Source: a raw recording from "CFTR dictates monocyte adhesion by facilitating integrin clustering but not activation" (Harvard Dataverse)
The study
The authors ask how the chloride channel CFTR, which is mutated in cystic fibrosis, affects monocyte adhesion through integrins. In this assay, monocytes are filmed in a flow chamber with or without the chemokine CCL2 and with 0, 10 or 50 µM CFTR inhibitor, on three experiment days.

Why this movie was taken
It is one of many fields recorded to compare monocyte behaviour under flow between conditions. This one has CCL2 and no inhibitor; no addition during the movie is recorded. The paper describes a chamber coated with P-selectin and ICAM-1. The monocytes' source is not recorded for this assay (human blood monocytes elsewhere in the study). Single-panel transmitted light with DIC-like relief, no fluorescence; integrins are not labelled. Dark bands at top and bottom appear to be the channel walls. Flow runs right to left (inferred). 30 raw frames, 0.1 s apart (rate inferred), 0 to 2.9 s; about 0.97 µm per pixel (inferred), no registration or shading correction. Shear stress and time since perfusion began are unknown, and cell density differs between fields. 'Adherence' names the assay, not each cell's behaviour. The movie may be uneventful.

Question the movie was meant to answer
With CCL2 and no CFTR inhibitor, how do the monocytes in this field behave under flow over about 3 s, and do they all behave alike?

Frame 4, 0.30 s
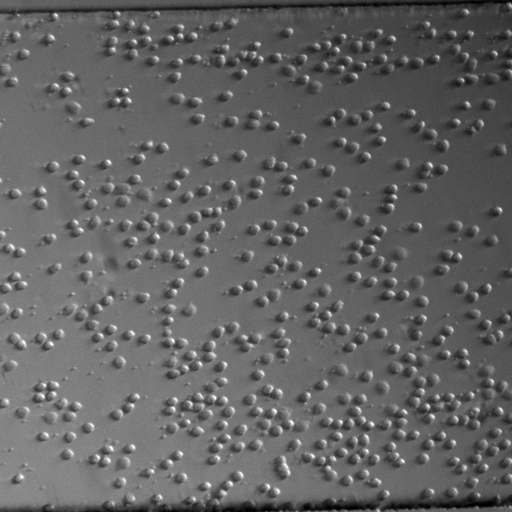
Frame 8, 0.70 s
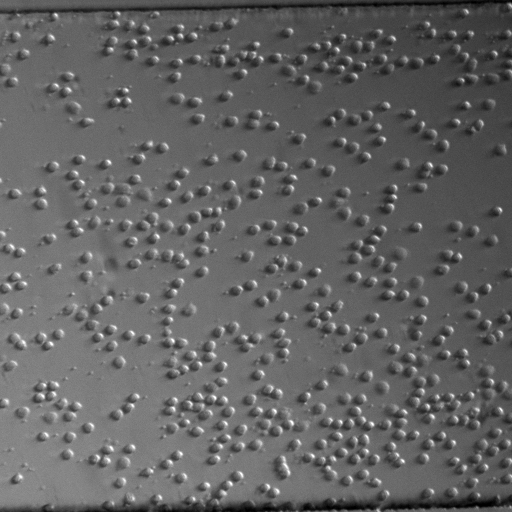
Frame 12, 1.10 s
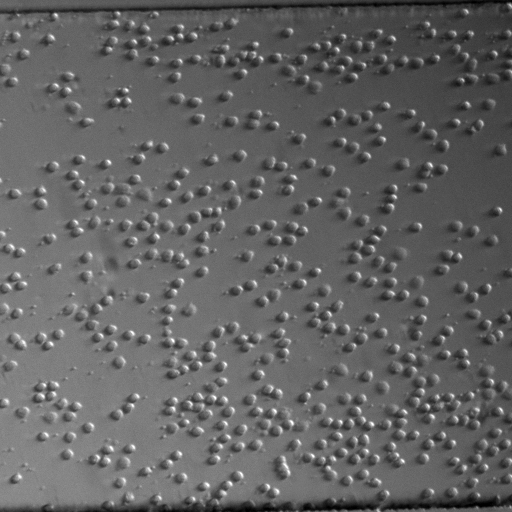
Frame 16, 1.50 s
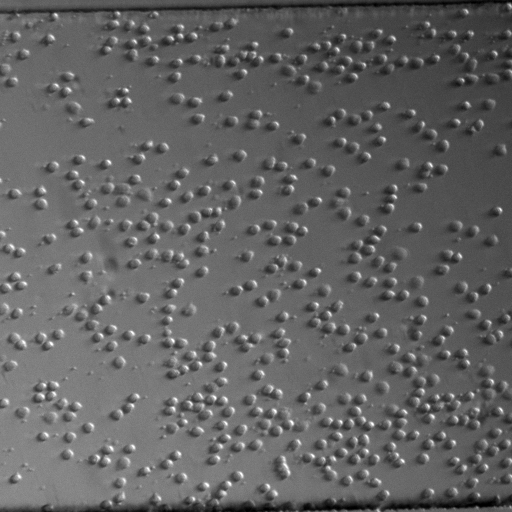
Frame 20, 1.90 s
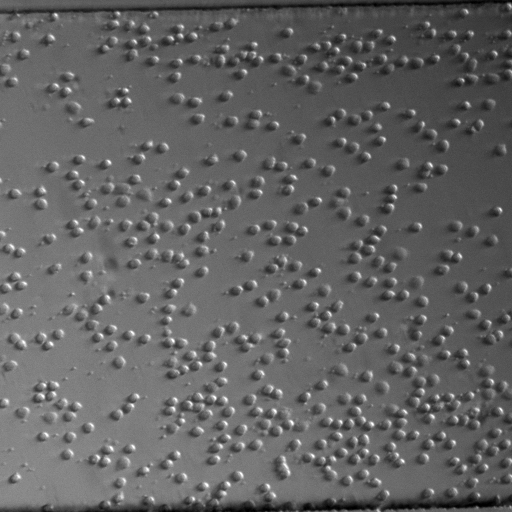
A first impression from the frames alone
A trailing speck stays put at first, then follows the creeping monocyte. Seen: the cell creeps downstream and a gap opens to the nearly fixed upstream speck; after about 1.5 s the speck starts to follow, and the two then advance together. Known: rolling leukocytes pull long membrane tethers anchored upstream. Inference: the speck may mark the anchor of such a tether, which becomes taut and then drags along the floor, making a moving rear anchor that slows the cell. Coincident motion of a separate loose particle remains possible.

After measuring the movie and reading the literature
A speck breaks loose, then trails a monocyte
In one case, a tiny speck on the chamber floor stayed put while a monocyte crept away, then hopped sideways and trailed the cell at a nearly fixed distance, but whether anything joins them could not be shown.

The test that would decide this, imaging a strand, cannot be run on unlabelled transmitted-light frames, and the one statistical test for a link failed its control. What follows is one cell-speck pair in one movie.

Most monocytes in this field hardly move in 3 s; a minority creep downstream. One of them starts with a speck about 4 um from its bright cap, on the upstream side. For 1.5 s the speck is fixed while the cap moves 4.8 px and the gap opens from 4.1 to 6.2 px. The speck then hops 3.3 px, nearly all of it sideways around the cell rather than toward it, and pauses for 0.3 s while the gap reaches 7.2 px. Only from about 2.1 s does it follow: both advance at 0.35 px per frame, and the gap contracts and holds at 6.56 +/- 0.09 px for the last 0.5 s. So the first reader was right about the fixed phase and the later following, but wrong that following begins at 1.5 s.

Is there a link? For it: equal final speed, a steady final gap, and the rarity of moving specks here (2 of 202 move over 1 px). Against it: the crosswise hop; small features elsewhere that move without a moving cell nearby; and the coupling test. The speck echoes its cell's speed 0.2 s later with r=0.91, but two of eight unrelated cells score 0.87 and 0.84 by the same procedure. Specks near three other creeping cells stayed put. The apparent strand is DIC shading. A link of some kind is a little likelier (45%, or 55% with the sliding anchor counted) than an independent particle (40%).

Does the speck slow the cell? Untested. The cell sped up after the hop and slowed as the speck followed (0.24, 0.51, 0.43, 0.30 px per frame), but it made a larger spurt and slowing (0.66 then 0.26) while the speck was fixed.

Could the data handling produce it? The hop and following appear in single raw frames without averaging, and drift is excluded. Two-dimensional projection could hide height changes: a hop may partly be a lift or tilt. The cap centroid is also not the cell centre, so cell rotation can change the gap. The 3 s excerpt shows only 0.5 s of constant gap, and this pair was picked by eye.

No clear repeat was found in five other movies, but that search was weak. The source paper could not be opened. Rear tethers, anchors, beads and swinging are established in neutrophils (PMC4928115; PMC8230032); a travelling rear anchor was not found in the passages read.

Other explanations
1) Independent loose particle released and carried by local flow beside the cell, about 40%. For: crosswise first hop while the gap still grew; coupling statistic matched by unrelated cells; in field 3 a few small features move 1.6-4.4 px without a moving cell nearby; near-isolated specks in fields 1 and 7 shift 1.4-1.7 px. Against: rarity of moving specks in this field; equal speed and steady final gap.
2) First reader's specific version, a load-bearing tether anchor that slides and slows the cell, about 10%. For: such anchors are known; the cell did speed up after the hop (0.24 to 0.51 px/frame) and slow as the speck followed (0.43, then 0.30). Against: the cell made a larger spurt and slowing with the speck fixed (0.66 then 0.26, frames 8-16), so that pattern needs no speck; mean speed is the same with the speck fixed or following (0.32, 0.35); no jump during the hop itself.
3) Particle on the cell surface throughout, about 3%: needs a stretching stalk, given the opening gap.
4) Imaging artefact, about 2%: see full report.

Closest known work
Nearest: PMC4928115 (opened, passages): neutrophils rolling on P-selectin. Same: upstream anchors 1-30 um behind the cell, grape-like beads on tethers, unlabelled cells also seen by DIC, tethers that detach and swing. Differs: labelled neutrophils with visible tethers; detachment gives a forward jump and sometimes a sling in front, not a speck trailing behind. Left as new, if a link were shown: a rear attachment that comes loose and then travels with a monocyte.
PMC8230032 (opened, passages): review; break at the anchor or mid-strand, retraction, fragments left behind; a travelling anchor is not in the passages returned.
PMC3656870 (opened, passages): AFM on THP-1 monocytes with MCP-1 and VCAM-1; long tethers held by integrin clusters; not a flow observation in the passages returned.
PMC5349612 (abstract only): adhesion footprints and rotation of rolling cells.

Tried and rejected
Velocity coupling as proof of a link: withdrawn, two of eight unrelated cells reach 0.84-0.87. Dark dot as a tether: DIC shading. 'No slowing when the speck followed': withdrawn, speeds cut both ways. First speck track jumped onto the cell, replaced by seeded centroids. Loose tracker: noise. Strict detectors: missed the known case.

